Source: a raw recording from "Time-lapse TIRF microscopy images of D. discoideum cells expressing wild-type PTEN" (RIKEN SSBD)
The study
PTEN is a PI(3,4,5)P3 phosphatase that shuttles between cytoplasm and plasma membrane. The collection has one field each of wild-type PTEN and seven mutants, PTEN1 to PTEN7, in which progressively more positive charge is removed from the c-alpha-2 helix of the C2 domain, plus one 8-frame close-up; it appears made to compare their membrane association (inferred).

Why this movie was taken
It is the PTEN1 field (number from the file name). The glass-facing membrane of a living cell, starved 4 h (cAMP pulses in the last 3 h) under agarose, is imaged by single-molecule TIRF. Grey is tetramethylrhodamine on PTEN1-Halo; small spots within the cell are labelled molecules at the membrane, and a spot can vanish by unbinding, blinking or bleaching. Spots outside are probably dye or debris. 243 consecutive frames, 33 ms apart, 1.90 to 9.97 s; earlier frames omitted for a fading glow, of which a trace may remain. No stimulus, drug or gradient is recorded. Listed scale 0.033 µm per pixel, unverified, perhaps twofold too small. Smoothed, background-subtracted, no bleaching correction; brightness not comparable between movies. Bright top band and dark left margin are probably artefacts.

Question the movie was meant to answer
Where do PTEN1 molecules appear on the membrane, how long do they stay, and do they move?

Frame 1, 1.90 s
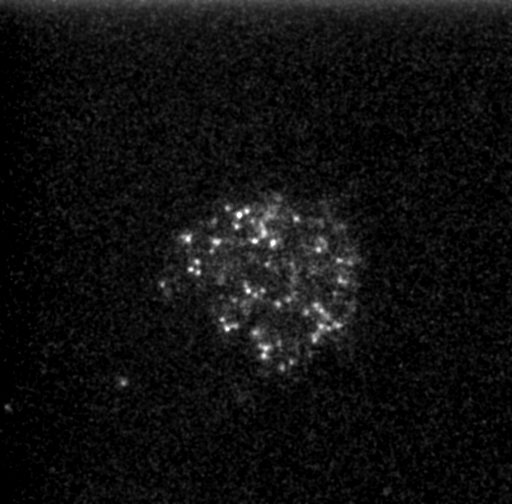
This Dictyostelium cell keeps its PIP3 in check with PTEN, a phosphatase that removes the 3-phosphate to give PI(4,5)P2 and must leave the cytoplasm and dock on the membrane to reach its substrate. In other work, docking relies on an N-terminal PI(4,5)P2-binding motif and on basic residues of the C2 domain that contact acidic lipids, and PTEN is depleted from PIP3-rich fronts and enriched at the sides and rear. PTEN1 is the first of the charge-removal mutants, so it probably tests how much a small loss of positive charge in the c-alpha-2 helix weakens the membrane hold. Cyclic AMP pulsing during starvation normally makes the cells chemotactically competent, but no gradient is recorded here.

PTEN1 still reaches the membrane: several dozen labelled molecules dot the irregular footprint of the cell on the glass. They sit both in the interior and near the edges, in loose groups with sparser patches between, and no broad sector is clearly free of them, so a PTEN-excluded front is not evident. Brighter or merged spots may be neighbours closer than the optical resolution rather than PTEN complexes. The faint haze between spots could be cytoplasmic or fast-moving PTEN1, or autofluorescence. Dwell time and movement need the following frames.

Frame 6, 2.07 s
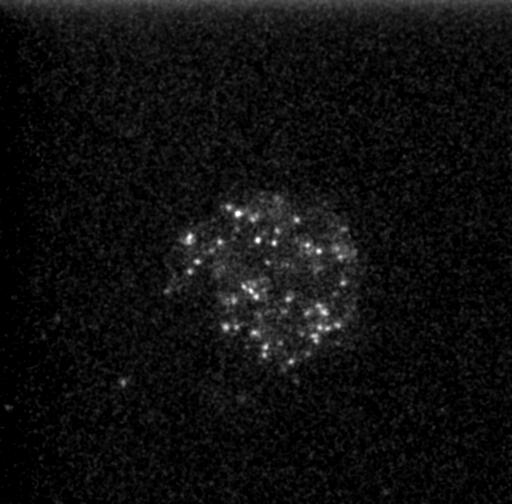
PTEN1 is now seen exchanging at the membrane on two time scales. Many molecules hold on: a pair near the upper-left edge, another in the upper interior and one at the lower-left edge stay in every frame, so those spots last at least 0.17 s, a lower limit because they were already there at the start. They shift by no more than about a spot width, which suggests slow diffusion or confinement, although neighbours could be replacing one another where spots crowd.

Other molecules are briefer. One of three neighbours on the left side drops out between 1.97 and 2.00 s, and a spot in the right interior lasts only about two frames. Such losses fit weak, reversible docking through electrostatic contacts, but single blinking or bleaching events look the same. Faster molecules would probably blur into the haze. The footprint barely changes, so cell movement does not explain this turnover, and no PTEN-free sector has formed.

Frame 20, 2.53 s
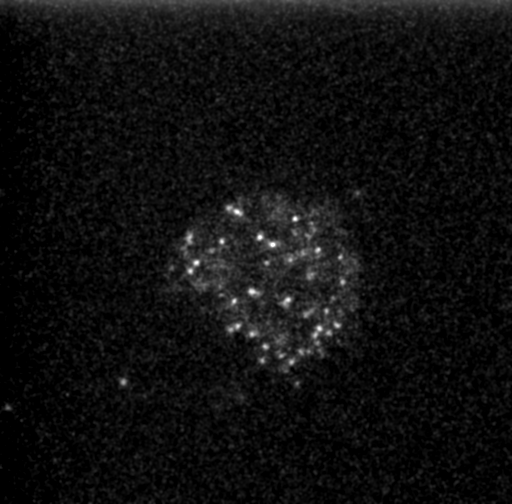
The longer-lived PTEN1 molecules keep their hold on the membrane while others turn over around them. The upper-left pair, the upper-interior pair and the two at the lower-left edge still sit within about a spot width of where they began, so if each is one molecule its stay is now at least 0.63 s. That strengthens the case for slow or confined motion, although dye stuck to the glass beneath the cell could look equally still, as a persistent spot outside it does.

Beside the upper-left pair, a third spot appears between 2.07 and 2.13 s, barely moves, dims by 2.37 s and is gone by 2.47 s. Its visible stay of roughly 0.3 s fits docking and release, but bleaching or blinking could have ended it. In the centre, a row of about three resolves to one main spot by 2.30 s, through loss of neighbours or small movements. Molecules still dot both interior and edges, with no sustained PTEN-free front.

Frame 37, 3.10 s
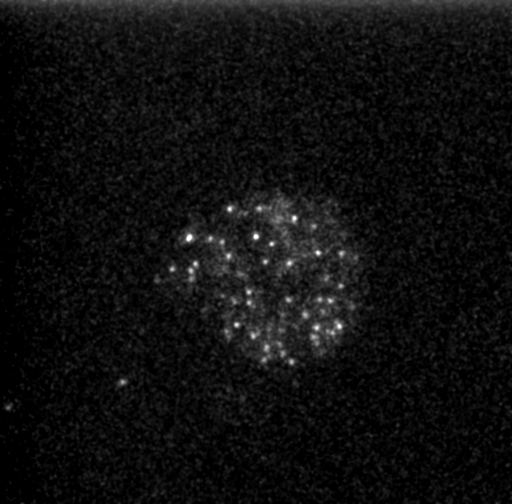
PTEN1's long-lived membrane population holds at most sites while a few of its members start to drop out, as if those molecules, too, are held only reversibly. One spot of the pair near the upper-left edge and one at the lower-left edge remain, but both of the upper-interior pair are still there, the inner one dimmer; if single molecules, these have stayed at least 1.2 s. The other upper-left spot joins a small crowd by 2.90 s and is no longer resolved at 3.10 s, when a spot lies farther along the edge. That could be release plus a new arrival, or one larger movement.

Two bright central spots dim by 2.73 s but leave fainter ones almost in place, which fits overlapping molecules losing a member by unbinding or bleaching. In the left-centre interior, two spots clear at 3.00 s are gone by 3.10 s, brief visits at most. The upper-interior spots creep only about a spot width, supporting slow or confined motion. No sustained PTEN-free front forms.

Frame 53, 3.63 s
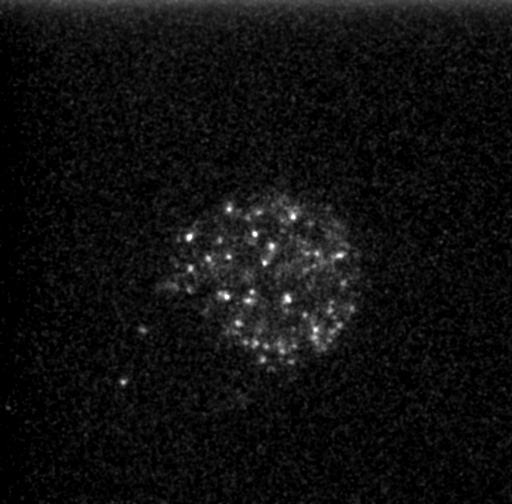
PTEN1 is being replenished at the membrane as it is lost, so the footprint stays populated while individual molecules change. Next to the upper-left interior, a spot appears between 3.47 and 3.53 s. At 3.60 s a bright pair lights up farther down, in the left-centre, where nothing distinct stood at 3.53 s. Meanwhile an interior spot right of centre, still faint at 3.37 s, is gone by 3.47 s, and a bright one at the lower right fades over about the same time. This balance probably reflects recruitment from a cytoplasmic pool that the shallow TIRF illumination spares from bleaching, although recovery from blinking could mimic arrival.

The upper-left edge, upper-interior and lower-left survivors persist almost in place, so, if single molecules, they have stayed at least 1.7 s. The long-lived population still loses members slowly: two molecules side by side on the left lobe since the start become one between 3.20 and 3.27 s, after at least 1.3 s. The central spot brightens by 3.37 s and holds its position, perhaps a second molecule docking nearby. There is still no PTEN-free front.

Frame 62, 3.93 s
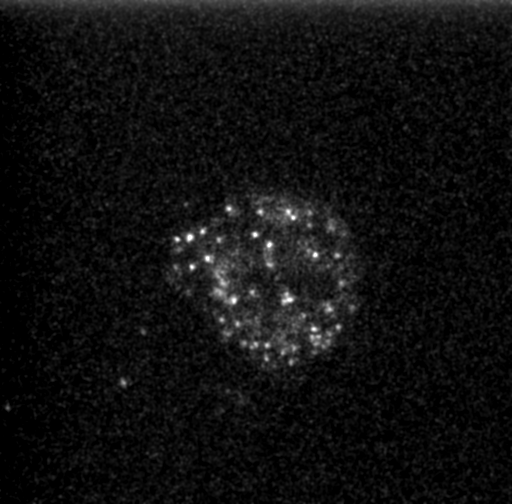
PTEN1 keeps being recruited to the membrane while other molecules leave within a few frames. A different long-stayer now gains company: beside the bright molecule on the cell's left shoulder, lit in every frame since 1.90 s and called the upper-left survivor from here on, a neighbour appears between 3.73 and 3.77 s and holds its place. A second, on the outer side, is clear by 3.90 s, making a row of three. Separate docking events probably explain this, although blinking recovery or lateral arrival is possible; closeness alone does not show that the molecules bind each other. The left-centre pair, by contrast, is already gone by 3.70 s, so its stay was under about 0.2 s, consistent with weak docking, though blinking or bleaching could end it too.

Some signal is smeared rather than punctate. By 3.93 s a hazy streak fills the left-centre membrane, perhaps PTEN1 diffusing too fast to resolve in one exposure, or crowded molecules. The bright central spot spreads into a small cluster by 3.90 s, probably through new neighbours. The upper-left and upper-interior survivors scarcely move, reaching at least 2.0 s if single molecules. No sustained PTEN-free front forms.

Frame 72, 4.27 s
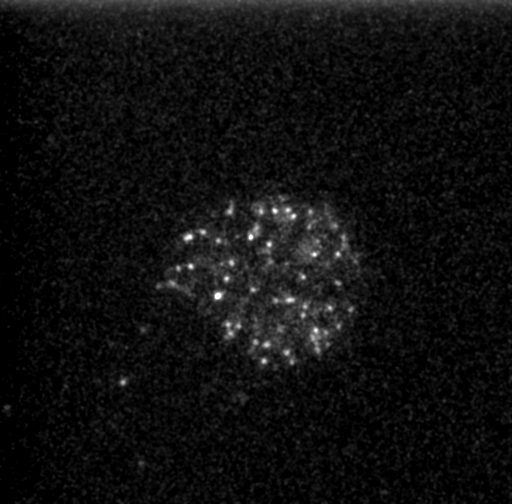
PTEN1 at the left-centre membrane goes from blurred to resolved, as if a fast or crowded population were giving way to separate, slower molecules. The hazy streak there loosens from 4.00 s, a few spots emerge by 4.10 s, and a chain of about four is clear at 4.17 s. Its lowest member then holds its place to 4.27 s and becomes the brightest in the cell, while the others thin to two. This fits docking or slowing of mobile PTEN1, but new arrivals replacing the haze would look the same.

The outer neighbour in the upper-left row is gone by 4.27 s, a visible stay of under about 0.4 s, limited by release or dye loss. The upper-left and upper-interior survivors shift no more than about a spot width, reaching nearly 2.4 s if single. A faint curved smear at the left edge appears only at 4.27 s: perhaps fast PTEN1, perhaps a thin protrusion.

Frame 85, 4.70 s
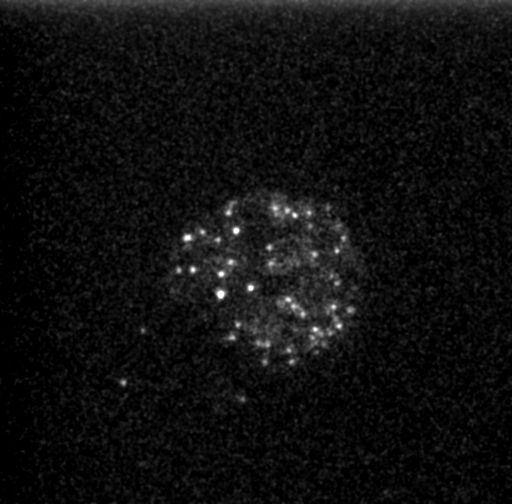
PTEN1 keeps a firm hold at a few sites while the membrane around them turns over. The bright left-centre molecule barely shifts from 4.27 s on, a stay of at least about 0.5 s, and the upper-left survivor reaches 2.8 s if single. In the upper interior, by contrast, a steady spot is gone by 4.57 s and a similar one stands several spot widths closer to the upper-left edge. That could be one large step, but a release plus a new docking fits better, because the spot scarcely moved before and the newcomer then stays put.

The centre-left spot doubles by 4.50 s, then tightens into one brighter spot, probably two molecules briefly side by side. A spot right of centre, steady to 4.40 s, is lost by 4.50 s, and the lower-left group thins, through unbinding or dye loss. Haze persists between spots, perhaps mobile PTEN1. The curved edge smear had faded by 4.33 s, making a protrusion less likely than fast-moving PTEN1.

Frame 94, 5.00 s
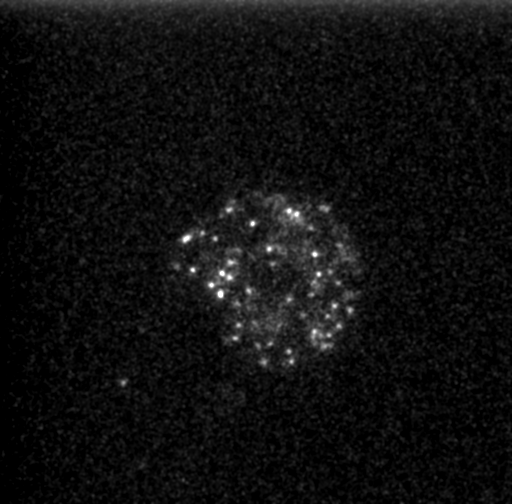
PTEN1 keeps swapping molecules at closely spaced membrane sites, and one exchange is now caught in progress. In the upper interior, the steady spot dims while a second stands about three spot widths farther into the cell at 4.90 s. By 4.97 s only the newcomer remains, and it then stays put. Seeing both together favours loss of one molecule and docking of another over a single large step, although a jump during one exposure could also leave two spots.

The bright left-centre molecule holds its place, now visible there for at least 0.7 s. Two neighbours join it by 5.00 s, forming a tight group of four, probably through separate dockings. Nearby, the centre-left spot doubles again by 4.83 s, then elongates and fades, consistent with two molecules moving slightly before release or dye loss. The short chain right of centre breaks up by 4.77 s. The upper-left survivor, at 3.1 s if single, now looks elongated, so it probably overlaps a neighbour. No PTEN-free front forms.

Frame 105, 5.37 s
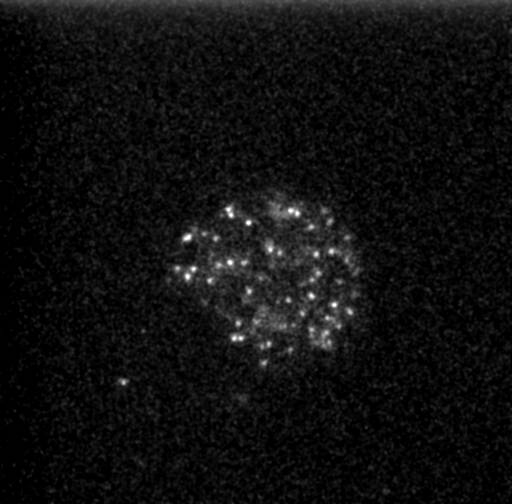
PTEN1 releases part of its tight left-centre group while other sites take on molecules. The bright left-centre molecule stays to 5.07 s and is gone by 5.13 s, so its visible stay ended after roughly 0.8 to 0.9 s almost in place. Its neighbour stretches at 5.13 s and is lost by 5.17 s. Unbinding would explain both losses, but bleaching or blinking would look the same. An upper member of the group remains, creeping about a spot width.

At the lower-left edge, a spot brightens and elongates at 5.13 s, then resolves into two side by side by 5.37 s. A second molecule probably docked there and the two drifted apart slightly. A new molecule also settles beside a steady one in the right interior by 5.30 s, and another joins the left-edge pair by 5.37 s.

The upper-left survivor reaches about 3.5 s if single; the upper-interior newcomer reaches nearly 0.5 s. The haze still suggests a mobile pool, and no PTEN-free front forms.

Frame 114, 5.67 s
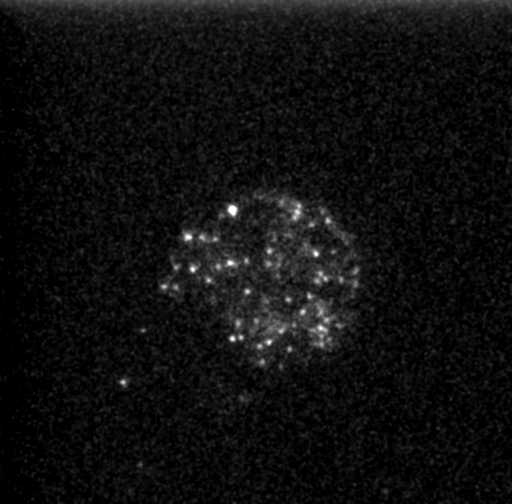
PTEN1 shows both docking modes again: brief visits beside molecules that stay put. In the left-centre, a molecule appears between 5.50 and 5.57 s, barely moves and is gone by 5.67 s, a visible stay under about 0.2 s. Two at the upper edge, clear at 5.50 s, are gone by 5.63 s. Weak docking fits, but blinking or bleaching could end each visit.

Near the upper edge on the left, a pair turns relative to each other, then draws together by 5.63 s into the brightest spot at 5.67 s. Two slowly moving molecules probably came within the resolution limit; that does not show binding.

At the lower-left flank, a faint patch at 5.43 s gives way to a spot at 5.47 s and two by 5.63 s, slightly outside earlier neighbours. Mobile PTEN1 may have slowed there, or the cell may have spread a little.

The upper-left survivor becomes compact again, supporting a lost overlapping neighbour, and reaches about 3.8 s if single.

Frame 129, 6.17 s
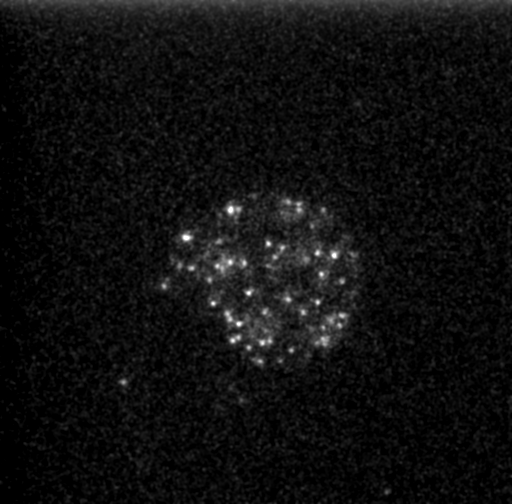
PTEN1 now takes up slots along the lower-left flank, a stretch that was sparsely marked at the start. A faint arc there at 5.83 s is followed by a discrete spot at 5.90 s, which stays almost in place to 6.17 s, at least 0.27 s. By 6.10 s several others line the same margin. New docking or slowing of mobile PTEN1 would explain this. Enrichment at a cell side fits PTEN's behaviour in other work, but a brief row is not proof of it.

In the right interior, a molecule docks beside a steady one by 5.77 s, and both hold position to 6.17 s, so the newcomer stays at least 0.4 s. Near the upper centre, one molecule is joined by a curved smear at 6.00 s, which resolves into separate neighbours by 6.10 s.

The upper-left survivor loses its row of inner neighbours by 5.83 s, yet persists, about 4.3 s if single; its brightening suggests overlap. No PTEN-free front forms.

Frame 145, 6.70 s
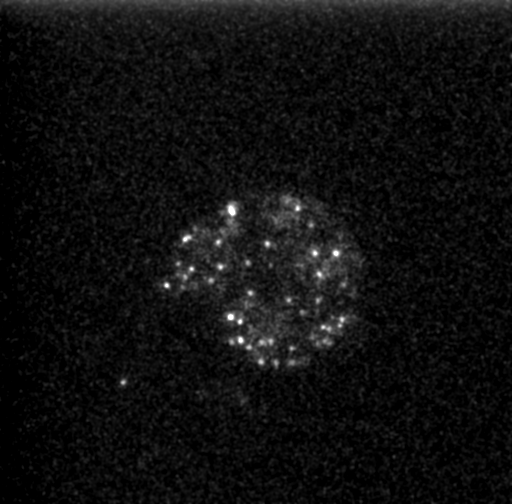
PTEN1 is released unevenly, with the left-centre membrane thinning while nearby margins keep their molecules. The left-centre haze resolves into a chain of spots by 6.44 s, but by 6.70 s only two clear ones remain there. The molecule in the bay of the left flank, nearly still since it settled there about 5.9 s, is lost between 6.54 and 6.57 s. With both its arrival and its loss seen, its visible stay was about 0.7 s. Unbinding fits, but bleaching or blinking would look the same, and slight lifting of this membrane from the glass is possible.

Just below, an elongated signal tightens by 6.44 s into one bright spot that holds to 6.70 s, probably two neighbours overlapping or one replacing them. A lower-interior spot is clear at 6.54 s but not at 6.44 or 6.60 s, a visit under about 0.2 s. Near the upper centre, haze lingers for several frames, perhaps mobile PTEN1.

The right-interior pair barely shifts, so its newcomer reaches about 0.9 s if single; the upper-left survivor reaches 4.8 s. No PTEN-free front forms.

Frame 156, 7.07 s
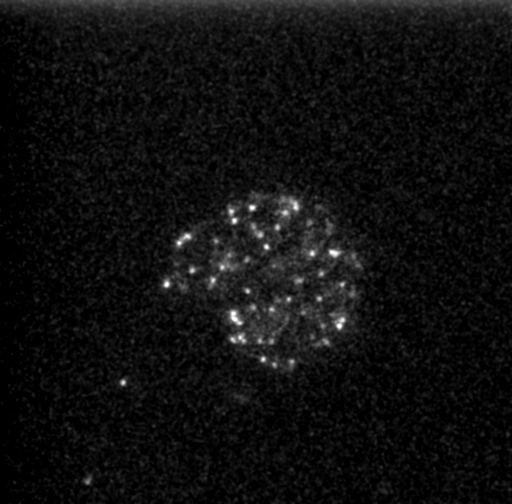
PTEN1 is being resupplied to the upper membrane, mostly beside molecules that stay put. The bright spot near the upper edge on the left dims by 6.77 s, probably losing one of two overlapping molecules. A neighbour then appears on its inner side between 6.84 and 6.90 s and holds to 7.07 s, and another joins along the edge by 7.00 s. Short-range docking fits, although blinking recovery could look the same. Several spots also emerge in the upper centre by 7.07 s, perhaps docking or slowing of mobile PTEN1.

The upper-left survivor stretches along the edge and resolves into two by 7.00 s, confirming overlap, so its 5.2 s can no longer be assigned securely to one molecule. In the bay, the bright spot and its neighbour become a short chain, while the left lobe thins. The right-interior newcomer reaches about 1.3 s if single. A spot outside the cell, new at 7.00 s, cautions that dye landing on glass can mimic docking. No PTEN-free front forms.

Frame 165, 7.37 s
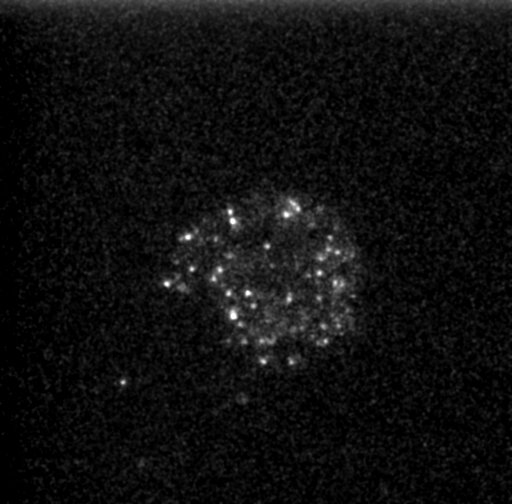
PTEN1 loses much of its new foothold in the upper centre: of the molecules clustered there at 7.07 s, only one clear spot is left by 7.37 s. That spot is not one of the newcomers. It is the inner member of the original upper-interior pair, lit in every frame and moving only in short steps, so it has stayed about 5.5 s if it is one molecule. The newcomers around it were thus mostly brief visits, which fits weak docking beside a stable molecule. An upper-edge molecule goes between 7.10 and 7.17 s, and others fade later. The gap is too new to call a PTEN-free front.

In the nearby upper-left pair, the inner spot vanishes at 7.24 s and is back in place at 7.27 s. Blinking explains this more simply than release and exact replacement, so some apparent exits are probably not unbinding.

Elsewhere, a bright spot at the lower-right margin is lost by 7.17 s, and the bay chain shrinks to one bright spot with a faint neighbour. The upper-left survivor's lower neighbour is lost by 7.24 s, but a bright spot persists. A right-side pair, resolved by 7.17 s, holds position for 0.2 s.

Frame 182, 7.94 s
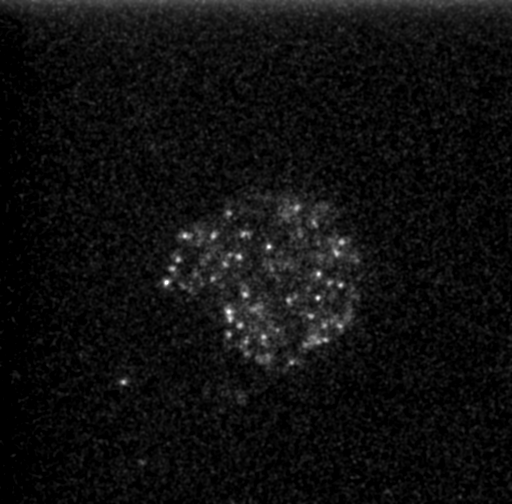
PTEN1 again keeps a long-lived, slowly moving minority amid turnover. The lone upper-centre molecule moves no more than about a spot width in this interval, reaching roughly 6.0 s since the start if single. Since haze persists and faint spots return around it, the earlier gap did not develop into a clear PTEN-free front.

In the bay, the bright spot holds to 7.47 s and is nearly lost by 7.57 s; a dimmer one is near the same place by 7.64 s, with a close neighbour. Loss of overlapping molecules followed by new docking fits, but blinking could contribute. Just above, two molecules sit side by side until 7.90 s, and at 7.94 s only the inner one continues, consistent with independent release or dye loss.

The inner member of the upper-left pair is gone by 7.40 s. About a spot width from its site, a bright pair lights up at 7.77 s, is down to one by 7.84 s and is gone by 7.87 s, brief visits of about 0.1 s. A left-flank newcomer lasts from 7.64 to 7.94 s, while the upper-edge cluster fades to haze with one clear spot, losing its resolved, slow molecules.

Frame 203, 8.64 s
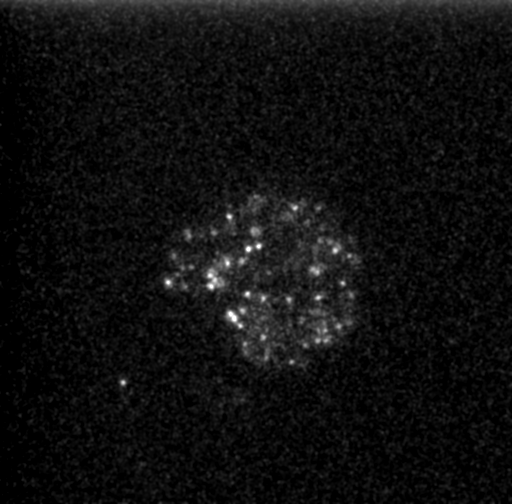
PTEN1 arrives in a local burst at the inner margin of the left bay: only faint spots stand there at 8.50 s, but by 8.64 s a tight cluster of at least three bright ones fills it. Several dockings, or slowing of mobile PTEN1, would explain this, as could a membrane patch settling closer to the glass. On the opposite flank, the bright signal tightens to 8.40 s and then stretches into a short row, probably overlapping molecules separating or being joined by others.

The lone upper-centre molecule gains a neighbour by 8.24 s, which holds almost in place for 0.4 s; a third, beside them from about 8.3 s, has gone by 8.50 s. The older one now creeps about a spot width toward its neighbour and reaches about 6.7 s if single, so slow diffusion fits better than strict immobility.

At the left edge, a line of four at 8.17 s is cut to its outermost bright member by 8.30 s. Unbinding fits, though dye loss or local lifting is possible. The outermost one belongs to the stable minority, in place since about 5.6 s. No PTEN-free front forms.

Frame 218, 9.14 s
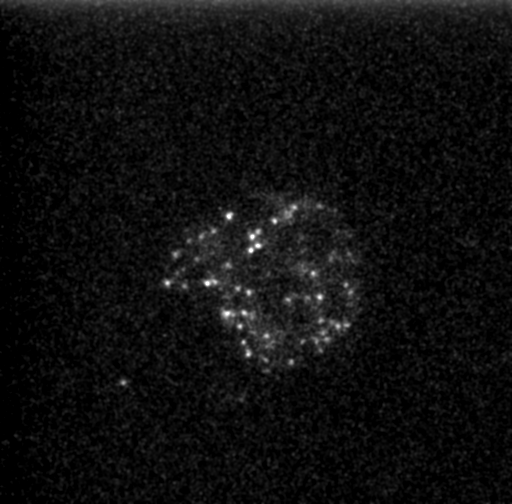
PTEN1 recruits molecules next to existing ones in the upper centre while the fresh cluster in the left bay falls apart. Above the upper-centre pair, a diffuse signal tightens into one clear spot by 8.80 s. A neighbour joins by 8.90 s, making a group of four that persists to 9.14 s with only small shifts. The original pair now reaches about 7.2 s and 0.9 s if each is one molecule. Such local retention could reflect favourable lipids or slow motion, but closeness does not show binding.

In the bay, the cluster is down to about two molecules by 8.80 s. These turn from stacked to side by side by 9.04 s, if they are the same two. The burst was therefore mostly short-lived, through release or dye loss.

At the upper edge, a hazy streak persists from 8.90 s, probably mobile or crowded PTEN1, and a spot beside it holds from 8.97 s. The upper right becomes sparse in resolved spots, but its faint haze and brief duration do not establish a PTEN-free front. A spot outside the cell, seen only from 8.80 to 8.97 s, again cautions that stray dye can mimic brief docking.

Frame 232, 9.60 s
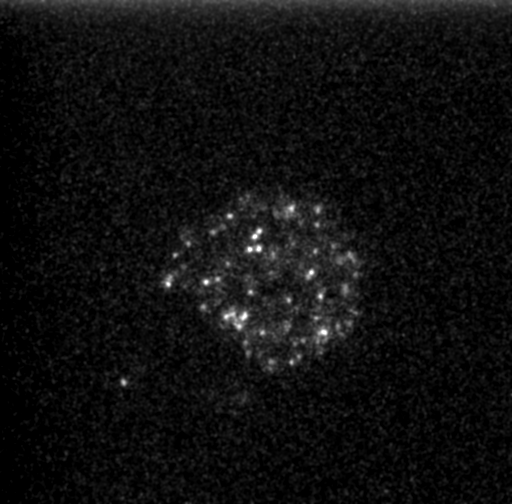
PTEN1 holds on in the upper centre while the nearby left margin turns over and gains membrane signal. All four upper-centre molecules remain. The lower two shift from a diagonal to side by side, about a spot width, so slow diffusion again fits better than fixed attachment. If each is single, their stays now reach about 7.7 and 1.4 s.

At the inner edge of the left bay, a bright molecule and an elongated group line up at 9.30 s but shrink to a pair by 9.37 s. A hazy patch there at 9.44 s has also gone by 9.54 s, probably brief dockings or mobile PTEN1. Within the former notch, a new spot holds from 9.37 to 9.60 s. Docking on membrane newly spread against the glass would explain it, though dye on glass is possible. Just below, a pair grows into a tight cluster by 9.60 s.

The upper right regains haze and spots, weakening the case for a PTEN-free front there.

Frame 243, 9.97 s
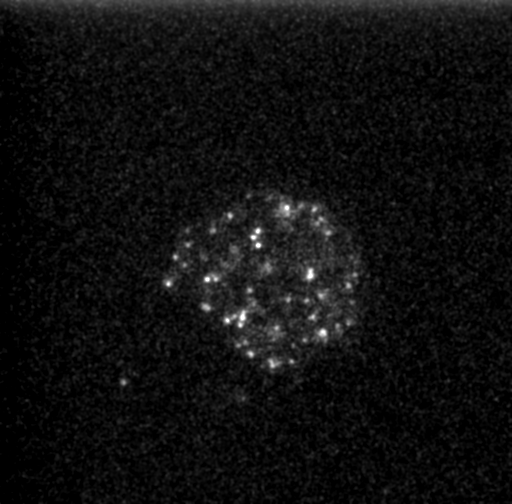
PTEN1 ends the movie as it began: a slow, long-lived minority sits among quickly exchanging molecules. In the upper centre, the younger of the lower two dims by 9.90 s and is gone by 9.97 s, while three stay. Its arrival at 8.24 s was also seen, so its visible stay was about 1.7 s, ended by release or dye loss. The older one has been followed since 1.90 s, at least 8 s if it is one molecule, drifting only about two spot widths. In the left interior, by contrast, a third molecule beside a pair appears by 9.67 s and is gone by 9.84 s, a visit under about 0.25 s.

The left-bay cluster thins by 9.67 s and is later partly rebuilt. At the upper edge, the hazy patch tightens to one bright spot by 9.90 s, perhaps mobile PTEN1 slowing. Spots line the upper-right margin by 9.97 s, arguing further against a PTEN-free front.

PTEN1 thus still docks across the footprint, mostly moving little once resolved. Whether its hold is weaker than wild type's needs the companion movie and bleaching-corrected dwell times.

